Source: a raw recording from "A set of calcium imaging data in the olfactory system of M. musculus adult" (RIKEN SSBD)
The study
In vivo two-photon GCaMP imaging of the adult mouse olfactory system, from sensory neurons to mitral/tufted cells. The collection was made to compare activity during nasal airflow (natural breathing, artificial sniffing or continuous flow) and during odors at several dilutions.

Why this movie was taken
It is one trial of a series pairing guaiacol 1:1000 or acetophenone 1:100 with periodic or continuous airflow; here acetophenone and continuous airflow, both inferred from file labels. The odor itself may be pulsed. The imaged structures are inferred to be mitral/tufted cell dendrites in olfactory bulb glomeruli; the GCaMP variant is not recorded. Both panels show the same 509 x 24 µm strip (0.66 µm per pixel). Top, gray: fluorescence. Bottom: dF/F against the mean of 47-52 s, blurred; black no change, red +30%, yellow +80%, white +150% or more, blue -25%, cyan -50%. Frames are 0.106 s apart, each the mean of 3 scans, covering 47.0-68.8 s of a 76 s recording. Stimulus times are not recorded; odor onset at about 54 s is inferred from sampled trials of the series. Motion and bleaching are uncorrected and detector offset is not subtracted, so tissue movement can also change dF/F.

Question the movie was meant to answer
Does fluorescence along the strip change around odor delivery under continuous airflow, and if so where, when and in which direction?

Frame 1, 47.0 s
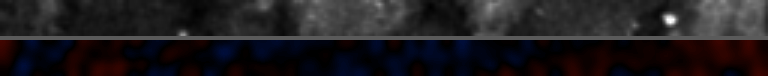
The strip most likely crosses several glomeruli of the olfactory bulb, where axons of sensory neurons expressing one odorant receptor converge and release glutamate onto the apical dendritic tufts of mitral and tufted cells. Calcium enters these tufts during synaptic input and spiking, and GCaMP reports it. Periglomerular and short-axon cells shape that output, partly by GABAergic inhibition, so an odor can raise calcium in some glomeruli and lower it in others. Sensory neurons also respond to airflow pressure, and breathing normally packages input into bursts; continuous flow should weaken that rhythm, letting the trial probe how acetophenone is represented without strong sniff-locked drive.

The tufts are now in their pre-odor state. Brighter, textured neuropil patches, one roughly 70 µm wide, probably mark glomeruli, with dimmer tissue between them. Resting brightness reflects indicator expression and focal depth as well as calcium, so it does not rank their activity. A compact bright spot about 8 µm across could be a small cell body or a strongly labelled process. The dF/F map holds only weak, mixed deviations, slightly positive toward the end beyond that spot; no glomerulus stands out as responding. These may be spontaneous fluctuations, noise or slight tissue movement.

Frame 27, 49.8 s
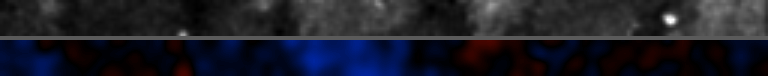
The mitral/tufted tufts are not silent before the odor. Their calcium probably rises and falls spontaneously, one glomerulus at a time. The roughly 70 µm patch falls about 12% below its mean near 47.9 s, then swings several times between about 5-8% above it (48.4, 48.8 and 49.2 s) and shorter dips, one of 10% at 48.6 s, before sinking about 14% low by 49.8 s. The changes fill the patch and largely stop at its borders, which strengthens its reading as one glomerulus. Tufts there share sensory input and, from other work, are coupled by gap junctions and glutamate spillover, so they tend to fluctuate together.

The narrower bright patch beyond it follows a different course, about 10% low at 48.8 s and slightly raised by 49.3 s, which argues against a uniform brightness change or breathing-locked drive common to all glomeruli. Because the reference mean includes these swings, a low value may be a lull between bursts rather than inhibition. Local tissue motion could contribute. No glomerulus has changed lastingly.

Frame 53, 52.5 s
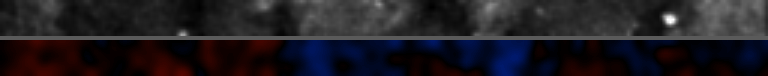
The mitral/tufted tufts are still in spontaneous, pre-odor activity, and each glomerulus appears to follow its own course. The 70 µm glomerulus not only recovers from its lull within half a second but overshoots to about 13% above its mean at 50.4 s, rises again by 7-8% near 51.4 and 51.9 s, and is about 5% low by 52.4 s. Such repeated reversals support reading the earlier low as a pause between bursts rather than lasting inhibition.

The narrower glomerulus stays raised from 49.8 to 51.1 s, peaking near 15% at 50.3 s, then drops to slightly below its mean by 52.5 s. An elevation over a second long probably reflects a slow burst; in other work, external tufted cells burst intrinsically and excite tufts of their own glomerulus. GCaMP's slow decay would prolong it.

The neuropil at the opposite end from the bright spot rises after 51.1 s to about 10% at 52.0 s. By 52.5 s a very faint rise also spans dimmer tissue between patches, so slight tissue tilt or focus drift is as plausible as activity. No glomerulus has clearly responded.

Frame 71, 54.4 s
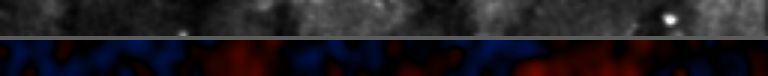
The mitral/tufted tufts remain in fluctuating baseline activity, with no sustained response yet as the inferred odor onset passes. The narrower glomerulus wavers by about 5% either way. The 70 µm glomerulus brightens across its whole width from 54.1 to 54.3 s, by at most about 10%, and is just below its mean by 54.4 s. This swing is no larger than its earlier ones, so another small spontaneous burst is the simplest reading. A small bright structure at the strip's edge dims at 54.1 s as the bright spot shifts by about 0.5 µm, but both reverse while the glomerulus is still bright, so tissue movement alone explains the swing poorly.

The far-end neuropil's rise has reversed, so it was not a lasting response. At 54.4 s the dimmer neuropil between the narrower glomerulus and the bright spot rises by about 4%. It could be another glomerulus beginning to receive odor-driven input, but one small rise cannot be told from the earlier fluctuations.

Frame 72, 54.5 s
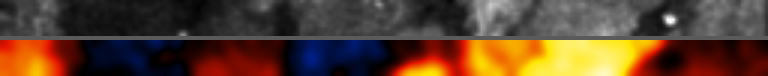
The mitral/tufted tufts of several glomeruli are now strongly excited, almost certainly by acetophenone reaching the nose. Within one frame, about 0.1 s, calcium rises roughly 95-115% in the neuropil between the narrower glomerulus and the bright spot. It rises about 60% in the narrower glomerulus and in a small area beside it, and about 45% in the far-end neuropil. Such a steep rise suggests synchronous glutamate release from many sensory axons, probably amplified by tufted-cell bursting and spillover between tufts.

The 70 µm glomerulus does not join in. Its slight dip is within its earlier range, so it probably lacks strong sensory drive; inhibition is not shown. This selectivity, sharp borders and the unmoved, nearly unchanged bright spot argue against tissue movement.

The weak rise at 54.4 s now looks like the response's leading edge, and that dimmer neuropil is probably a glomerulus with low resting fluorescence.

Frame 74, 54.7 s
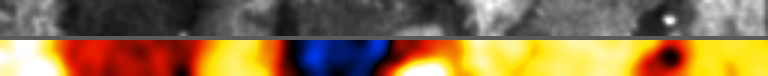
Acetophenone is now recruiting more glomeruli, with staggered onsets. The mitral/tufted tufts beyond the bright spot, barely active at 54.5 s, climb to about 65% by 54.6 s and 85% by 54.7 s. A dim region between the far-end neuropil and the 70 µm glomerulus follows the same course, its fibrous processes brightening. The far-end neuropil and the small area beside the narrower glomerulus reach about 130-150%, while the earliest responder is just past its peak. The dark tissue beside the far-end neuropil comes later still, at about 25% by 54.7 s; this could be weak activation or out-of-focus light. These lags of 0.1-0.2 s probably reflect differences in receptor sensitivity and in each glomerulus's circuit.

The 70 µm glomerulus instead sinks slightly further, to about 10% below its mean, although its neighbours are bright. Scattered light would raise it, so suppression is possible, through short-axon and periglomerular cells or through reduced sensory input, but the dip is still within its earlier range.

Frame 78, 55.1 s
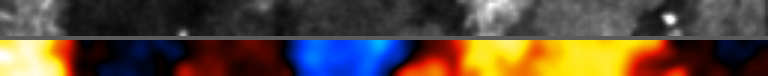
The odor-driven glomeruli now separate by how long they stay excited. In the far-end neuropil mitral/tufted calcium stays near 120%, and the narrower glomerulus and the early responder beside it decline smoothly to about 80%. Beyond the bright spot it falls from 85% to about zero by 55.1 s, in the fibrous region from 85% to under 10%, and in the small area beside the narrower glomerulus from about 140% to 45%. The dark tissue beside the far-end neuropil peaks near 38% at 54.8 s and also returns to zero. The near-synchronous fall points to a brief pulse of input ending in several glomeruli at once, possibly sharpened by periglomerular and short-axon inhibition. Glomeruli that stay high probably keep receiving glutamate or are driven closer to saturation.

The 70 µm glomerulus edges up almost to baseline at 54.8 s, then sinks across its width to about 28% below its mean, about twice its deepest earlier lull. Losing scattered light could not carry it below baseline, so its tufts are now suppressed, by interneurons or by loss of tonic sensory input. In other work, most suppressed mitral/tufted glomeruli also lose glutamate input [PMC8059884], so local inhibition need not be the main cause.

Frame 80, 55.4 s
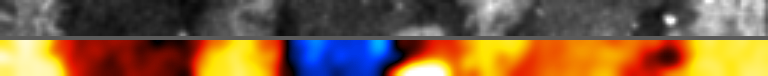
Several glomeruli fire a second burst while others only hold or decline, so the odor response is becoming rhythmic in some channels. Beyond the bright spot, mitral/tufted calcium jumps from about zero to roughly 50% by 55.3 s and nearly 100% by 55.4 s. The fibrous region, at 80%, and the small area beside the narrower glomerulus, at about 140%, climb with it. Their low at 55.1 s was therefore a trough between bursts, not the end of the response.

The roughly 0.6 s spacing could reflect pulsed odor, residual breathing or rebound bursting of external tufted cells; one repeat within the trial cannot separate these. The wave is no simple replay, because the early responder keeps falling, to about 57%, and the narrower glomerulus slides to 70%, while the far-end neuropil stays above 110%.

The 70 µm glomerulus eases only slightly, from 28% to about 23% below its mean, as both neighbours brighten, consistent with inhibition that outlasts the trough, or with loss of tonic input. The bright spot shifts by no more than about 1 µm, so movement cannot account for rises this large and selective.

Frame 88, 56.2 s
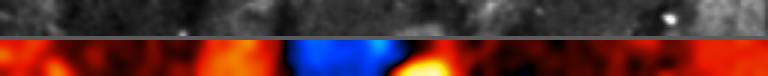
Acetophenone responses now divide into rhythmic and steadily fading channels. Mitral/tufted calcium beyond the bright spot, in the fibrous region and in the small area beside the narrower glomerulus falls to a trough at 55.7 s, rebounds strongly by 55.9-56.1 s and declines again by 56.2 s. This third burst, about 0.6 s after the second, makes a shared rhythmic drive likelier than independent tufted-cell rebounds. Guaiacol trials of the same series show bursts at nearly the same recording times, so pulsed odor delivery fits better than residual breathing. The dark tissue beside the far-end neuropil also pulses weakly, peaking at 55.5 and 56.1 s.

The narrower glomerulus and early responder instead slide to near baseline without a clear rebound, probably through receptor adaptation, presynaptic inhibition or both. The far-end neuropil combines modulation with decline.

The 70 µm glomerulus stays suppressed but follows the pulses, easing to about 12-16% below its mean with each burst and returning to 28% low between them. Weak rhythmic excitation probably rides on inhibition or lost tonic input. Beyond the bright spot the fall from 80% to 10% takes about 0.2 s, close to the limit of fast GCaMPs, so slight focus shifts could sharpen the troughs.

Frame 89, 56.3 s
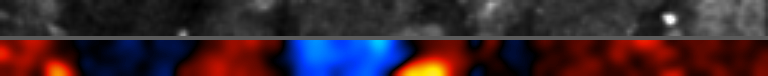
The rhythmic channels are entering another trough, probably as the shared drive to their mitral/tufted tufts briefly weakens. Calcium beyond the bright spot falls from about 33% to 10% above baseline, and in the fibrous region from about 43% to 15%. This follows the lows at 55.1 and 55.7 s by roughly the same 0.6 s, supporting a regular input such as pulsed odor.

The small area beside the narrower glomerulus also falls, from about 105% to 70%, but keeps a high floor, so its tufts probably still receive strong input or clear calcium more slowly. The narrower glomerulus now sits at baseline, consistent with adaptation or inhibition.

The 70 µm glomerulus is about 29% below its mean. Its small dip, in step with the trough, could reflect weak pulsed excitation being withdrawn, less scattered light or a small focus shift. The uneven losses argue against a uniform brightness change, but not local movement.

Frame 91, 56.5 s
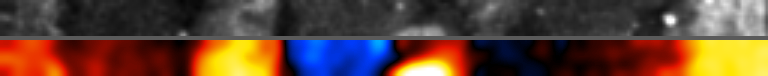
The rhythmic channels fire a fourth burst, again about 0.6 s after the last, so a recurring drive such as pulsed odor still fits best. Mitral/tufted calcium beyond the bright spot climbs from about 10% to 45% and then 90% in two frames. The fibrous region barely moves at first, then jumps to about 75%. At odor onset the two rose together, so this lag of under 0.1 s has developed during the response and probably reflects adaptation or local circuit changes, not a fixed order of sensitivity. The small area beside the narrower glomerulus again reaches about 140%.

The early responder instead slips to around baseline and the narrower glomerulus stays there, so their tufts no longer follow the drive, probably through adaptation or presynaptic inhibition. The 70 µm glomerulus eases from about 29% to 22% below its mean between two bursting neighbours, still clearly suppressed.

Slight movement, under about 1 µm, may accompany the burst; the large selective rises are harder to explain that way.

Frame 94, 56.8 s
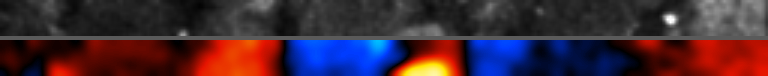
Two glomeruli excited at odor onset are now sinking into suppression while the rhythmic channels complete their fourth burst. The narrower glomerulus slides stepwise from about baseline to 20% below it, and the early responder follows more weakly, to about 6% low. Their decline begins at 56.6 s, while mitral/tufted calcium beyond the bright spot and in the fibrous region is still near its peak of 95-100%, so a uniform loss of brightness cannot explain it. Adaptation that merely cancelled the odor response should return these tufts only to baseline; going below it suggests added inhibition from periglomerular or short-axon cells, or lost tonic input, which adaptation of the sensory neurons could itself cause.

By 56.8 s the bursting channels fall to roughly 25-35%, the small area beside the narrower glomerulus to about 100%, and the far-end neuropil to near baseline. The dark tissue beside it pulses again at 56.6 s, on the same rhythm, as that neuropil declines. The 70 µm glomerulus eases to about 12% low with the burst, then returns to 24%.

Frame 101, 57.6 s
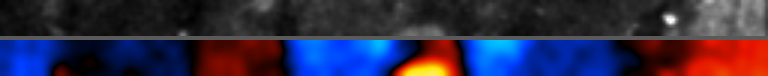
The far-end neuropil now joins the glomeruli that were excited at odor onset and then suppressed. Its calcium is near baseline until 57.2 s, then slides to about 18% below it by 57.6 s without following the fifth burst. The narrower glomerulus deepens to about 33% low and the early responder to about 13%, again suggesting delayed inhibition by periglomerular or short-axon cells, or weakened tonic input. Neither recovers when the rhythmic channels do, which argues against a focus shift.

The rhythmic channels trough at 56.9 s, peak at about 80-100% at 57.2 s and fall by 57.5 s, keeping the roughly 0.6 s spacing. Mitral/tufted calcium beyond the bright spot again rises slightly ahead of the fibrous region, and at 57.6 s it turns upward, starting a sixth burst, while the fibrous region still declines. The dark tissue beside the far-end neuropil joins the fifth burst, reaching about 33%, and the small area beside the narrower glomerulus pulses from a higher floor.

The 70 µm glomerulus eases by more than half, to about 12% low at 57.3 s, then returns to 28%. The easing is even across its width and not confined to the edges near its neighbours, so weak pulsed excitation riding on suppression explains it better than scattered light.

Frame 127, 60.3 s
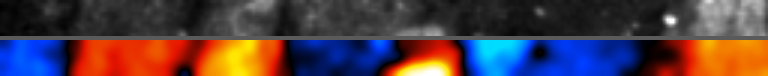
Acetophenone's late response is a stable mosaic, with rhythmic excitation in some glomeruli and deepening suppression in others. The dark tissue beside the far-end neuropil is a full member of the rhythmic group: it pulses from about zero to 30-45% on every cycle, peaking at 57.9, 58.4, 59.1, 59.7 and 60.2 s. Each rise is nearly even across about 70 µm and stops sharply at the still-suppressed far-end neuropil, so out-of-focus light is unlikely. This is probably another glomerulus with low resting fluorescence whose tufts receive weaker odor drive.

Mitral/tufted calcium in the fibrous region and beyond the bright spot keeps peaking at about 75-100% every 0.6 s, with troughs near 58.1, 58.75, 59.3 and 59.9 s. Amplitudes hardly shrink over these cycles, so these tufts adapt little to the repeated drive.

The narrower glomerulus sinks to about 40% below its mean and the early responder to roughly 20%, supporting sustained inhibition or lost tonic input. The 70 µm glomerulus eases to about 8-12% low with each burst and returns to about 24% low between them, so weak pulsed excitation rides on its suppression.

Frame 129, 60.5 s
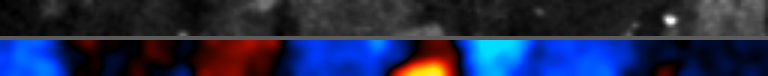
The rhythmic channels drop together into another trough, about 0.6 s after the low near 59.9 s, so the recurring drive has persisted late into the acetophenone response. Within two frames, mitral/tufted calcium beyond the bright spot falls from about 55% to just below its baseline, lower than in any earlier trough, and in the fibrous region from about 60% to 12%. The small area beside the narrower glomerulus declines only to roughly 70%, again keeping its higher floor.

The weakly driven glomerulus beside the far-end neuropil falls from about 36% to zero in step with them, as it has on earlier cycles, so it follows the same pulses.

The narrower glomerulus and far-end neuropil barely change, which argues against a uniform brightness loss. The 70 µm glomerulus sinks from about 11% to 22% low as both neighbours dim, as expected if weak pulsed excitation was masking its suppression. Such fast declines may still include slight focus movement.

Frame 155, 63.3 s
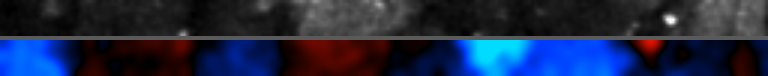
The odor-locked drive has probably ended: the rhythmic channels fall silent and the 70 µm glomerulus is released from suppression. The last burst peaked near 60.2 s and the next one, due near 60.8 s, does not come. Between 60.5 and 61.0 s, mitral/tufted calcium in the small area beside the narrower glomerulus drops from about 70% to 10%, then settles at baseline. The tufts beyond the bright spot dip to about 26% below baseline near 60.9 s and recover by 61.5 s, the dark tissue beside the far-end neuropil dips by 13% and recovers alike, while the fibrous region stays 10-17% low. Such undershoots suggest inhibition or depressed input briefly outlasting the drive.

The 70 µm glomerulus passes baseline at 61.3 s and reaches about 12% above it by 61.6 s, then fluctuates between about zero and 16%. Its neighbours are dim, so scattered light cannot explain the recovery; lifted inhibition or returning tonic input is likely. A rebound above baseline is less certain, because it only slightly exceeds the pre-odor swings.

The narrower glomerulus (about 45% low), early responder and far-end neuropil (both 25-30% low) do not recover, so their suppression outlasts the drive.

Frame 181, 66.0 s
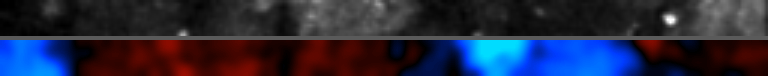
The glomeruli are recovering from acetophenone at different rates, with slow upward drift replacing the fast bursts. Mitral/tufted calcium in the fibrous region climbs from about 10% below baseline to zero by 64.1 s and roughly 10% above by 65.6 s. Returning tonic input or lifted inhibition probably drives this climb, as a synchronous burst would be faster. The weakly driven glomerulus beside the far-end neuropil reaches only about 12% by 64.4-64.8 s, while the 70 µm glomerulus fluctuates between about zero and 15%. Their different timing suggests separate activity.

The narrower glomerulus (about 45% low, deepest in its core), early responder and far-end neuropil (both roughly 25-30% low) barely change. All three were strongly excited at odor onset, so lingering sensory adaptation or presynaptic inhibition is plausible. Their sharp borders and the lack of a comparable loss elsewhere argue against focus drift.

The small area beside the narrower glomerulus, so strongly pulsed earlier, stays about 5% below baseline. A different small wedge, in the dark gap between the early responder and the bright spot, is up by about 10-20% and eases slightly by 66.0 s; it may be a fine process or the edge of another glomerulus.

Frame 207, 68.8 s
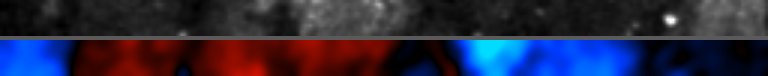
The driven glomeruli have settled back into weak, separate fluctuations, while those excited first by acetophenone stay suppressed to the end of the movie. Mitral/tufted calcium in the 70 µm glomerulus swings between about 2 and 23% above baseline. The fibrous region follows a different course, rising to about 15-20% and levelling off, so the two probably follow local or spontaneous input, not a shared drive. The weakly driven glomerulus beside the far-end neuropil holds near 10%. The small wedge between the early responder and the bright spot fades to zero by 68.4 s, and the tufts beyond the bright spot end at about baseline.

The narrower glomerulus (about 40% low, 50% or more in its core), the early responder and the far-end neuropil (both about 27% low) hardly change, so their suppression lasts at least 11 s. Such a deep loss implies substantial tonic calcium before the odor; in other work, basal glomerular activity depends partly on sensory-neuron firing and nasal airflow [PMC13116878]. Lingering inhibition or sensory adaptation could hold it down; selective sharp borders, and other glomeruli at or above baseline, make bleaching an unlikely cause.

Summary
The strip probably crosses several olfactory bulb glomeruli, where sensory axons excite mitral/tufted tufts and local interneurons shape their output. From 47 to about 54.4 s, the tufts showed weak fluctuations, largely separate between glomeruli. At 54.5-54.7 s, several glomeruli brightened steeply with staggered onsets, almost certainly driven by acetophenone; the 70 µm glomerulus sank to 28% below baseline by 55.1 s. Responses then diverged. The tufts beyond the bright spot, the fibrous region, the small area beside the narrower glomerulus and, more weakly, the dark tissue beside the far-end neuropil gave ten bursts every 0.6 s, peaking from 54.7 to 60.2 s with little loss of amplitude. The 70 µm glomerulus stayed suppressed but eased with each burst. The narrower glomerulus, early responder and far-end neuropil faded, then fell below baseline from 56.8-57.6 s. After 60.5 s the pulsing stopped, probably because odor drive ended. The 70 µm glomerulus recovered to about 0-20% above baseline, the fibrous region recovered slowly, and the three faded glomeruli stayed about 25-45% low through 68.8 s.

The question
Yes for where, when and in which direction; the cause is only partly answered. Weak baseline deviations at 47.0 s give way at 54.5 s to strong, sharply bounded increases. Four regions pulse upward ten times until about 60.5 s, one glomerulus decreases (56.3 s) and later recovers, and three increase and then stay low (60.3, 68.8 s). Selective borders, different time courses and spot displacement of only about 1 µm argue against movement alone. One periodic-flow acetophenone trial of the series has a 0.6 s rhythm before odor, of about 20-27% in the 70 µm glomerulus and beyond the bright spot, against about 1% here, so continuous flow does remove the sniff-locked baseline drive. In that trial the 70 µm glomerulus is first excited by the odor and on average not suppressed, and the fibrous region pulses less, so airflow mode may reshape odor responses. Odor and airflow timing are unrecorded, there is no blank, and one trial per condition cannot establish this. Uncorrected offset makes exact amplitudes uncertain.

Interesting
1. Several glomeruli burst together ten times at 0.6 s despite continuous flow, with no matching rhythm before odor. Both guaiacol continuous-flow trials of the series also pulse from 54.7 to 60.3 s at nearly the same clock times, so pulsed odor delivery is far likelier than residual breathing. In other work, mitral/tufted cells can follow odor fluctuations up to 20 Hz [PMC9145232]. The rhythm is certain, its source nearly so. Record odor concentration and respiration to settle it.

2. Three glomeruli excited at onset end below baseline for at least 11 s. The same three do so under periodic flow, but in the guaiacol trials the early responder and far-end neuropil end near baseline and the narrower glomerulus only slightly low, so the effect is odor-specific, needs no continuous flow and is not bleaching. It could be sensory adaptation, presynaptic inhibition or lost tonic input. In other work, habituation after long odor exposure was mainly peripheral [PMC4585128]. The undershoot is fairly certain, the mechanism open. Image sensory terminals, and block GABA-B and dopamine D2 receptors.

3. The 70 µm glomerulus is suppressed by acetophenone between active neighbours, yet guaiacol excites it. Interglomerular inhibition is possible, but suppressed mitral/tufted tufts usually also lose glutamate input [PMC8059884], so reduced sensory drive fits as well. Suppression in this trial is fairly certain; rebound is doubtful, since its later rise barely exceeds its baseline swings. Image glutamate in the same glomerulus, or silence short-axon cells, over repeated trials.

